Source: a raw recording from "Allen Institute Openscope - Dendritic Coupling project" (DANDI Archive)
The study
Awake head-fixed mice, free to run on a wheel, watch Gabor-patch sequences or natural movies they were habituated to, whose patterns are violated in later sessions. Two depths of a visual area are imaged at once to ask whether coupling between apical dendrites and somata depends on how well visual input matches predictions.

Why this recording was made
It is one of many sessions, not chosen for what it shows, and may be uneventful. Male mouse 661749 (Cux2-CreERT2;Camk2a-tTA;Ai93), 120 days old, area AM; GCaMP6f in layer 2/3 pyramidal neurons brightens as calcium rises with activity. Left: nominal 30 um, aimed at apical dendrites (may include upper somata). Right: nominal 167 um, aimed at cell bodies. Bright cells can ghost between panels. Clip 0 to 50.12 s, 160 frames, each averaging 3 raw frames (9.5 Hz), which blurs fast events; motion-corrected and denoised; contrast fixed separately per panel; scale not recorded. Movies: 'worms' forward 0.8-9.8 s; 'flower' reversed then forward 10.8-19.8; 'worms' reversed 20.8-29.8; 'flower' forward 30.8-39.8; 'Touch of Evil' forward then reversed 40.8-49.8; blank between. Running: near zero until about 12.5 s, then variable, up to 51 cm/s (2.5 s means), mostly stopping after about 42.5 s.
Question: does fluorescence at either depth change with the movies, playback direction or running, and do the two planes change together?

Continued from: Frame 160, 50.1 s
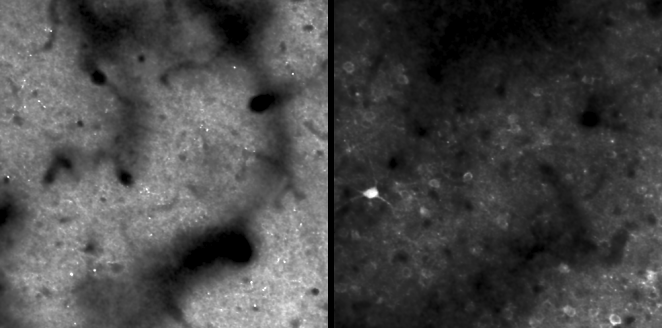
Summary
Layer 2/3 pyramidal neurons combine input to their apical tufts near the pia with basal input and fire from deeper somata. GCaMP6f reports the resulting calcium entry and clearance. Over 50 s, discrete activity was sparse. Two deep neurons, one hidden at rest, fired together at 7.2 s. A dim soma brightened at 13.9 s, and the very bright neuron and its dendrites peaked at 16.1 s and had mostly recovered by 17.0 s. Two deep neurites recurred: an edge process at 1.6, 5.7, 9.8, 25.2 and 45.6 s, and a punctum at 15.4, 25.8, 31.8 and 41.3 s. The lower-edge neuron burst at 43.5 s and recovered within about two seconds, and a branched superficial spot above it lit up at the same moment. Superficial puncta otherwise fluctuated individually. Beneath these events both planes shared a weak field-wide signal: up from about 10 s, highest at 17 to 19 s (about 5% superficially, 7 to 8% deep, above the display floor), smaller rises near 30 and 40 s, and lowest at the end (about 4 and 6% below the early rest).

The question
The movie answers partly. The two planes do change together: their field-wide signals correlate at 0.97. But this need not be dendrite-soma coupling, because dark vessel lumens rise in step, and another mouse that never ran shows similar covariation (0.90). Shared neuropil activity, blood absorption and common laser or detection changes all fit, and hemodynamics alone produce about 1% at locomotion onset in layer 2/3 of mouse V1 [PMC12119086]. The shared signal shows no consistent step at movie onsets or offsets. It began to rise before running, fell as running sped up and correlates only weakly with speed (about 0.2), though it ended low after running stopped. Deep transients were about as frequent at rest (0.9 per second) as in the running period (0.8). Direction cannot be judged: each condition occurs once, and it is confounded with running for 'worms'. Several deep structures fired within half a second of the 40.8 s onset, but only once. For coupling, the 43.5 s pair is the one candidate; it is more likely real than a ghost, but no trunk was traced. Weak responses could be missed after averaging and denoising.

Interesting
First, the superficial spot at 43.5 s. It is smaller than the soma below, off its centre, fades sooner, and is accompanied by a punctum over no bright deep structure, while the very bright neuron's burst left no ghost. Back-propagating spikes invading the tuft would explain it, as would a tuft event helping to drive the burst. My confidence that it is real is moderate. Crosstalk-corrected raw data from the whole session, checking whether spot and soma repeat together, plus a z-stack to trace the trunk, would test it.

Second, recurrent deep neurites. The edge process fired three times about four seconds apart during forward 'worms' at rest, then during reversed 'worms' while running and again in 'Touch of Evil'. The punctum's events recruit fainter neighbours, which suggests a cell or dendrite just out of focus. I am fairly confident of the recurrence and less of the source. Repeats of each movie, and soma-dendrite tracing, would separate stimulus locking from spontaneous bursting.

Third, visible brightness is a poor guide to activity. The neuron at 7.2 s was almost invisible at rest, partly through vessel shading, whereas the very bright neuron, which saturates the display so that nuclear filling cannot be judged, fired only one clear burst. Heavy indicator expression could disturb its calcium buffering. I am fairly confident; activity-based segmentation, a structural label and unsaturated data would test it.

